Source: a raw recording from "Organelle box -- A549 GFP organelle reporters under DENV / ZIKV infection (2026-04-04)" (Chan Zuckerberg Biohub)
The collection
Live A549 human lung adenocarcinoma cells, each well carrying one GFP-tagged organelle marker, were imaged in 3D on a spinning-disk confocal under three conditions: uninfected, Dengue virus and Zika virus. The GOLGA2 line has two sets of wells (B1 to B3 and B4 to B6), with 18 fields per condition.

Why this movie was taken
It is one uninfected control field (well B1), for comparison with infected wells filmed the same way. It was not chosen for what it shows and may be uneventful. Left panel: GFP-tagged GOLGA2, a Golgi marker, as a maximum projection that may not span the cells' whole depth; gamma 0.7, fixed contrast, and the brightest parts can saturate. Right panel: the same field in label-free phase, one plane. Both are grey. There are five frames, at 0, 6, 12, 18 and 24 h after the first; filming began a few hours after virus was added to the infected wells. Scale 0.352 µm per pixel. Cells can move, divide or detach unseen between frames. No correction for bleaching, drift or focus was added. No channel reports infection, and the predicted nucleus and membrane channels are not shown.

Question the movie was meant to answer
Without virus, what do the Golgi marker's shape, position and brightness, and the cells' number and form, do over 24 h?

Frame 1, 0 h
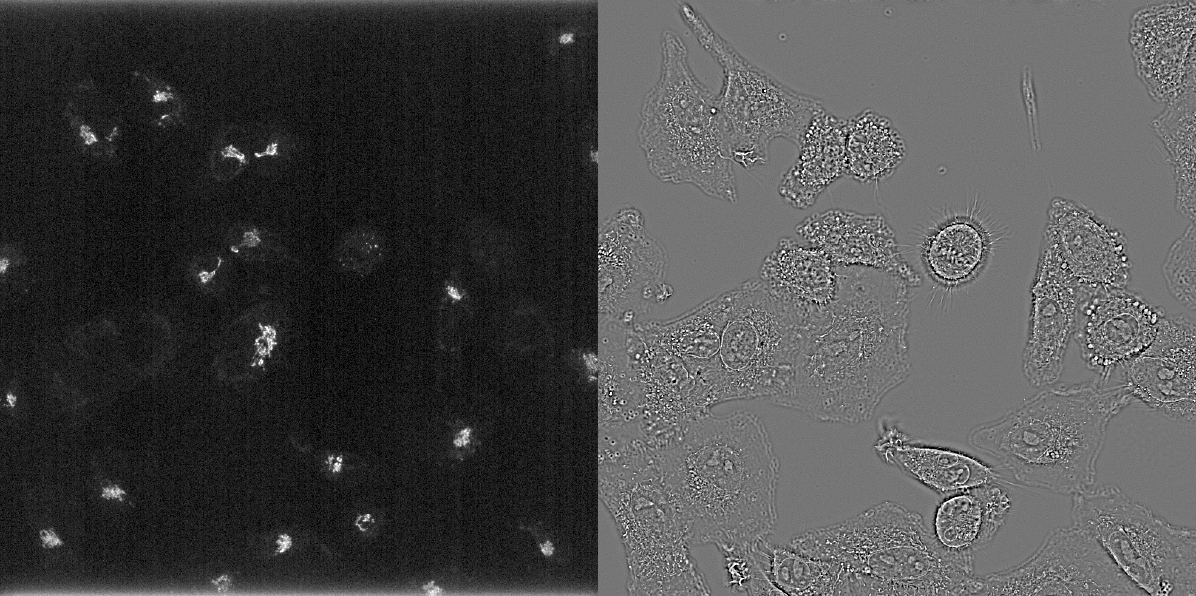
These are A549 lung epithelial cells, spread in loose islands with bare substrate to grow into. GOLGA2 (GM130) is a matrix protein on the cis face of the Golgi, where it helps tether vesicles arriving from the ER and link stacks into a ribbon. In interphase, dynein normally gathers that ribbon around the centrosome beside the nucleus. Dengue and Zika replicate on ER membranes and their particles leave through the Golgi, so this uninfected field tests how much the organelle changes through growth, movement and division alone.

Most labelled cells are in the interphase state, with one compact, bright, knotted Golgi; one large flat cell holds a much more extended ribbon. Several cells show only faint haze, probably because they express little tagged protein.

One cell is very likely in mitosis: it has rounded up on radiating retraction fibres, and its GOLGA2 is scattered into small puncta over diffuse signal. In other cells, CDK1 phosphorylation of GM130 contributes to this disassembly. A second rounded cell, lower in the field, keeps a clustered Golgi, so rounding alone does not disperse it. Two neighbouring pairs have Golgi with tails reaching toward each other, perhaps recent sisters rebuilding their ribbons, though their division was not filmed.

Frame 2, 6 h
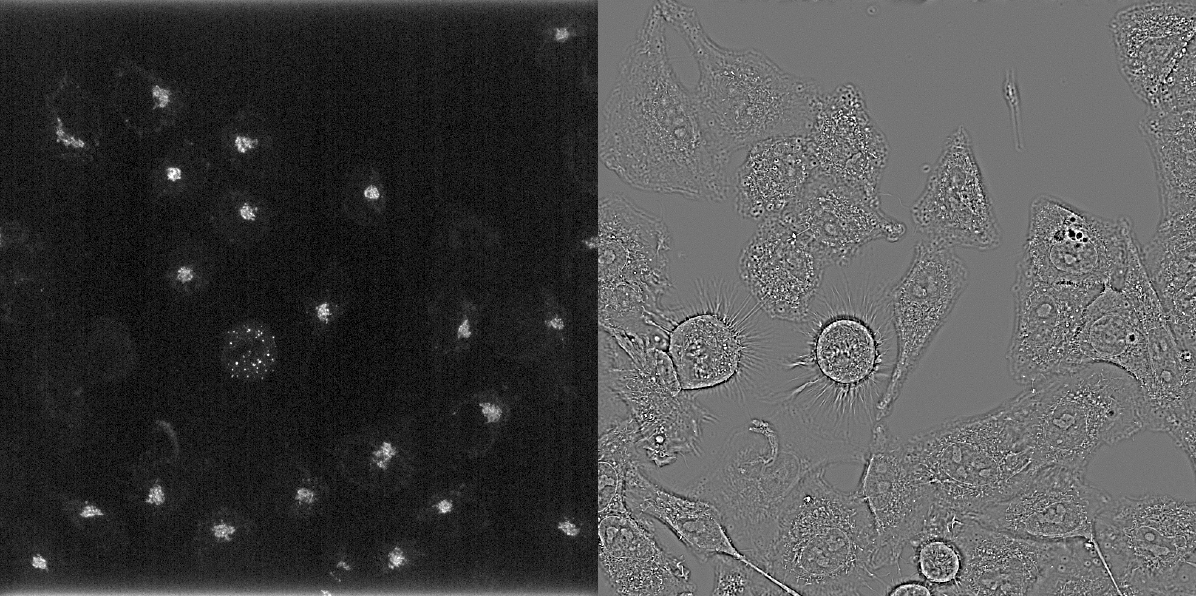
The culture is cycling, and the Golgi comes apart and re-forms with it. The mitotic cell from 0 h has very probably divided: two spread neighbours now occupy its site, each with one compact GOLGA2 cluster. Division itself fell between frames, but scattered Golgi fragments can evidently be regathered within 6 h, presumably by dynein carrying them toward each daughter's centrosome.

The large flat cell has probably gone the other way. Where its extended ribbon lay, a round cell on retraction fibres now holds dozens of bright puncta over diffuse signal, as expected of mitotic Golgi disassembly. In RPE1 cells the ribbon spreads along the nucleus in S and G2 (PMC7290758), so the stretched form at 0 h may have been pre-mitotic. A second cell beside it has rounded similarly, but shows almost no GOLGA2; it lies among the weak expressers, so its Golgi state is unreadable. At the lower edge two round cells touch, perhaps new sisters; the one fully in view is only about 15 µm wide and holds a small GOLGA2 cluster with lesser pieces on the side toward its partner.

The two tailed pairs now appear as four adjoining cells, each with a compact, tailless Golgi, which fits sisters finishing ribbon assembly but does not prove it. Interphase Golgi elsewhere remain mostly compact and similarly bright, so dispersal here tracks mitosis rather than general Golgi stress.

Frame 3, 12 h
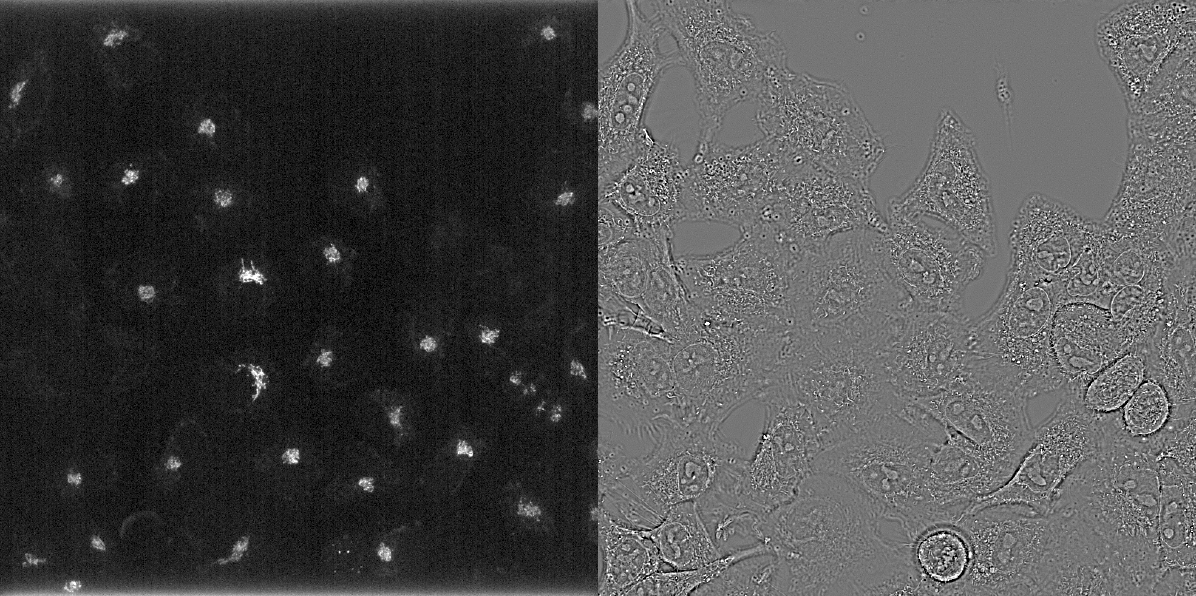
Division is adding cells, and the Golgi is visible here at two stages of rebuilding. Where the cell with scattered puncta had rounded up at 6 h, two broad, flat cells now lie side by side, very probably its daughters. Each has a bright, extended GOLGA2 ribbon with thin arms, about twice the typical Golgi's area and signal, resembling the large flat cell's ribbon at 0 h. In RPE1 cells the Golgi is compact in G1 and spreads later (PMC7290758). Daughters at most 6 h old should be in G1, so cycle stage alone explains these ribbons poorly; a stretched Golgi may be a trait of this lineage, of strong expressers or of well-spread cells.

Toward the right, two rounded cells pressed together are probably newly divided sisters. Each has a larger outer GOLGA2 cluster and smaller pieces facing its sister. In other cells, late mitotic Golgi often reforms as two such bodies, one near the midbody, before merging (PMC5879097).

The weakly labelled round cell is also gone, replaced by flat cells. Daughter spreading and probably migration have closed much of the central gap, while most other Golgi stay compact. The round cell low in the field shows only faint puncta, possibly another mitosis. A round cell also stood there at 6 h; if it is the same cell, it may have been round longer than an ordinary mitosis lasts.

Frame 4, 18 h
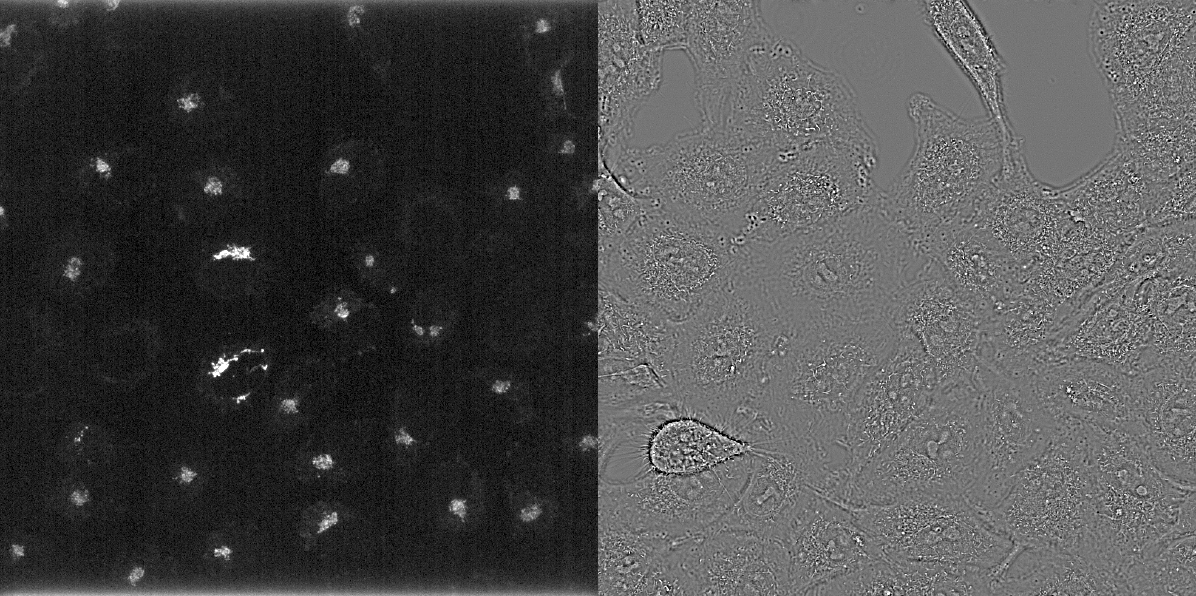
Two neighbouring cells, the probable sisters noted at 12 h, are still enlarging the field's most extended Golgi. Their GOLGA2 signal has risen by roughly a third in one and by more than half in the other, while their neighbours' has not, which argues against a focus effect. The upper ribbon is now a thick band along one side of the nucleus. The lower has spread from about 14 to 22 µm, curving around what is probably the nucleus with separate pieces on its far side. They may be growing their Golgi during interphase, with unusually high expression or weaker gathering at the centrosome. In RPE1 cells the ribbon leaves the centrosome in S phase and extends along the nuclear envelope (PMC7290758), so the lower cell may be entering that state. Continued spreading argues against unfinished post-mitotic rebuilding, but does not separate a cell-specific trait from cell-cycle progress.

The pressed-together sisters and the low round cell are no longer round. Flat cells occupy those sites, fitting respreading, though individual identities are uncertain. A teardrop-shaped cell on retraction fibres now holds only a few GOLGA2 puncta, perhaps early mitosis or simply retraction of a weak expresser.

The islands have joined across the lower gap, and a spindle-shaped cell with a long, probably trailing tail occupies the open space above. Compact Golgi still predominate.

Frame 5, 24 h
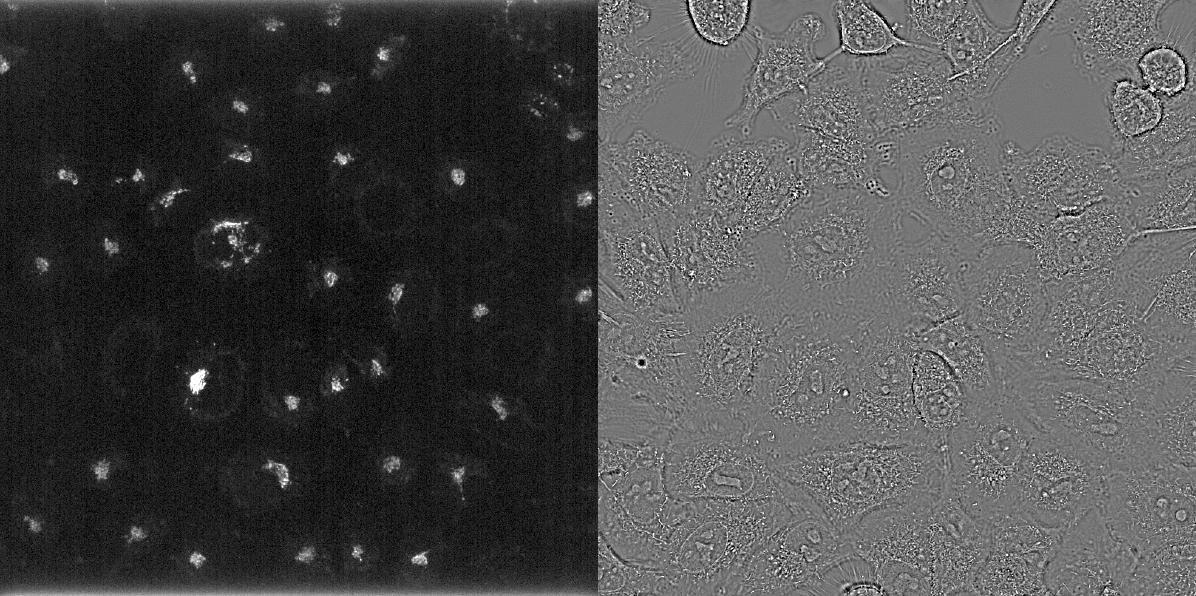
Two neighbouring cells, the probable sisters with the brightest Golgi, have remodelled them in opposite directions. If they have kept their places, the lower has drawn its curved ribbon into one dense GOLGA2 cluster with a few outlying puncta, presumably by dynein-driven gathering. The upper has opened its thick band into a dimmer, broken network partly encircling the nucleus, over faint haze. Total GOLGA2 signal in each is nearly unchanged since 18 h, as far as saturation allows, so Golgi membrane has been redistributed rather than made or lost. The upper cell is still flat with nucleoli visible, so it is not in rounded mitosis. A ribbon spread around the nucleus is typical of S and G2 in RPE1 cells (PMC7290758), and 12 to 18 h after its probable birth that is plausible here, though simple rearrangement is not excluded. The divergence weakens the idea that a stretched shape is a stable trait.

Near the upper right, two touching round cells each hold scattered GOLGA2 puncta, fitting newly divided sisters before Golgi reassembly. The teardrop cell's site is now flat, but its fate is uncertain.

Elsewhere, compact Golgi persist as the sheet fills in. They have become smaller and fainter: the typical Golgi carries about a third less signal than at 0 h, while their number has nearly doubled. Division sharing Golgi among more, smaller cells is one likely cause; bleaching or cell depth may add to it. Without virus, then, dispersal is limited to a few cells, chiefly rounded ones, and can reverse within hours.

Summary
A549 cells keep the Golgi compact through much of interphase, probably through dynein-driven gathering at the centrosome, and take it apart to divide. GOLGA2 marks both states. At 0 h most labelled cells hold one tight Golgi, while a rounded cell, very likely mitotic, has scattered puncta. By 6 h two flat cells with compact Golgi occupy its site, and a neighbour with an extended ribbon appears to have rounded and dispersed its own. At 12 h its two probable daughters are flat and carry extended ribbons, while another rounded pair has clustered but divided Golgi. By 18 h the ribbons of the first pair have brightened and spread further; by 24 h one has condensed and the other opened into a broken network around the nucleus, with little change in total signal. A new round pair near the upper right holds scattered puncta. Meanwhile division, spreading and probably migration turn loose islands into a nearly continuous sheet, covering about 60% of the field at first and about 95% at the end, with gaps remaining mainly near the top. Divisions themselves fell between frames.

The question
Partly answered. Every frame shows that most labelled uninfected cells keep one compact Golgi, beside the nucleus where phase shows one clearly. Brightness does not hold steady: the typical Golgi loses about a third of its signal and shrinks over 24 h, while labelled Golgi rise roughly from the low twenties to the high thirties and the field's summed Golgi signal grows only modestly. Division into smaller cells would give this, but bleaching, cell depth and migration across the field edges may contribute; two other uninfected fields showed smaller or no steady decline. Dispersal appears mainly in rounded cells (0, 6, 12, 24 h) and seems reversible within 6 h, but the 24 h network in a flat cell is an exception. Identities across gaps, centrosome position and absolute brightness remain uncertain, and one field cannot show how virus differs.

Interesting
1. An extended ribbon at 0 h is followed, after apparent mitosis, by extended ribbons in both probable daughters at 12 h. In RPE1 cells the Golgi is compact in G1 and spreads around the nucleus in S and G2 (PMC7290758). That could explain the mother but not daughters at most 6 h old, so Golgi form may also follow inherited size, ploidy or expression level; these are the field's brightest Golgi. Confidence is moderate for the pattern and low for inheritance. Ten-minute imaging with lineage tracking, DNA content and an untagged Golgi marker would test it.

2. Those two Golgi diverge by 24 h, one dense and one a broken network in a flat cell. Their near-constant totals point to redistribution. The network could be S- or G2-phase spreading around the nucleus, stress or rearrangement. The divergence is fairly clear if the cells kept their places; its cause is unknown. A FUCCI cell-cycle reporter with a centrosome marker and unsaturated summed 3D intensity would help.

3. Some cells show almost no compact GOLGA2, only haze, including one rounded cell at 6 h. Uneven or silenced tagging is likeliest; true Golgi loss is less likely. Confidence is moderate. Antibody staining for total GM130 and a second Golgi protein would decide, and matters because such cells could be misread as virus-dispersed.

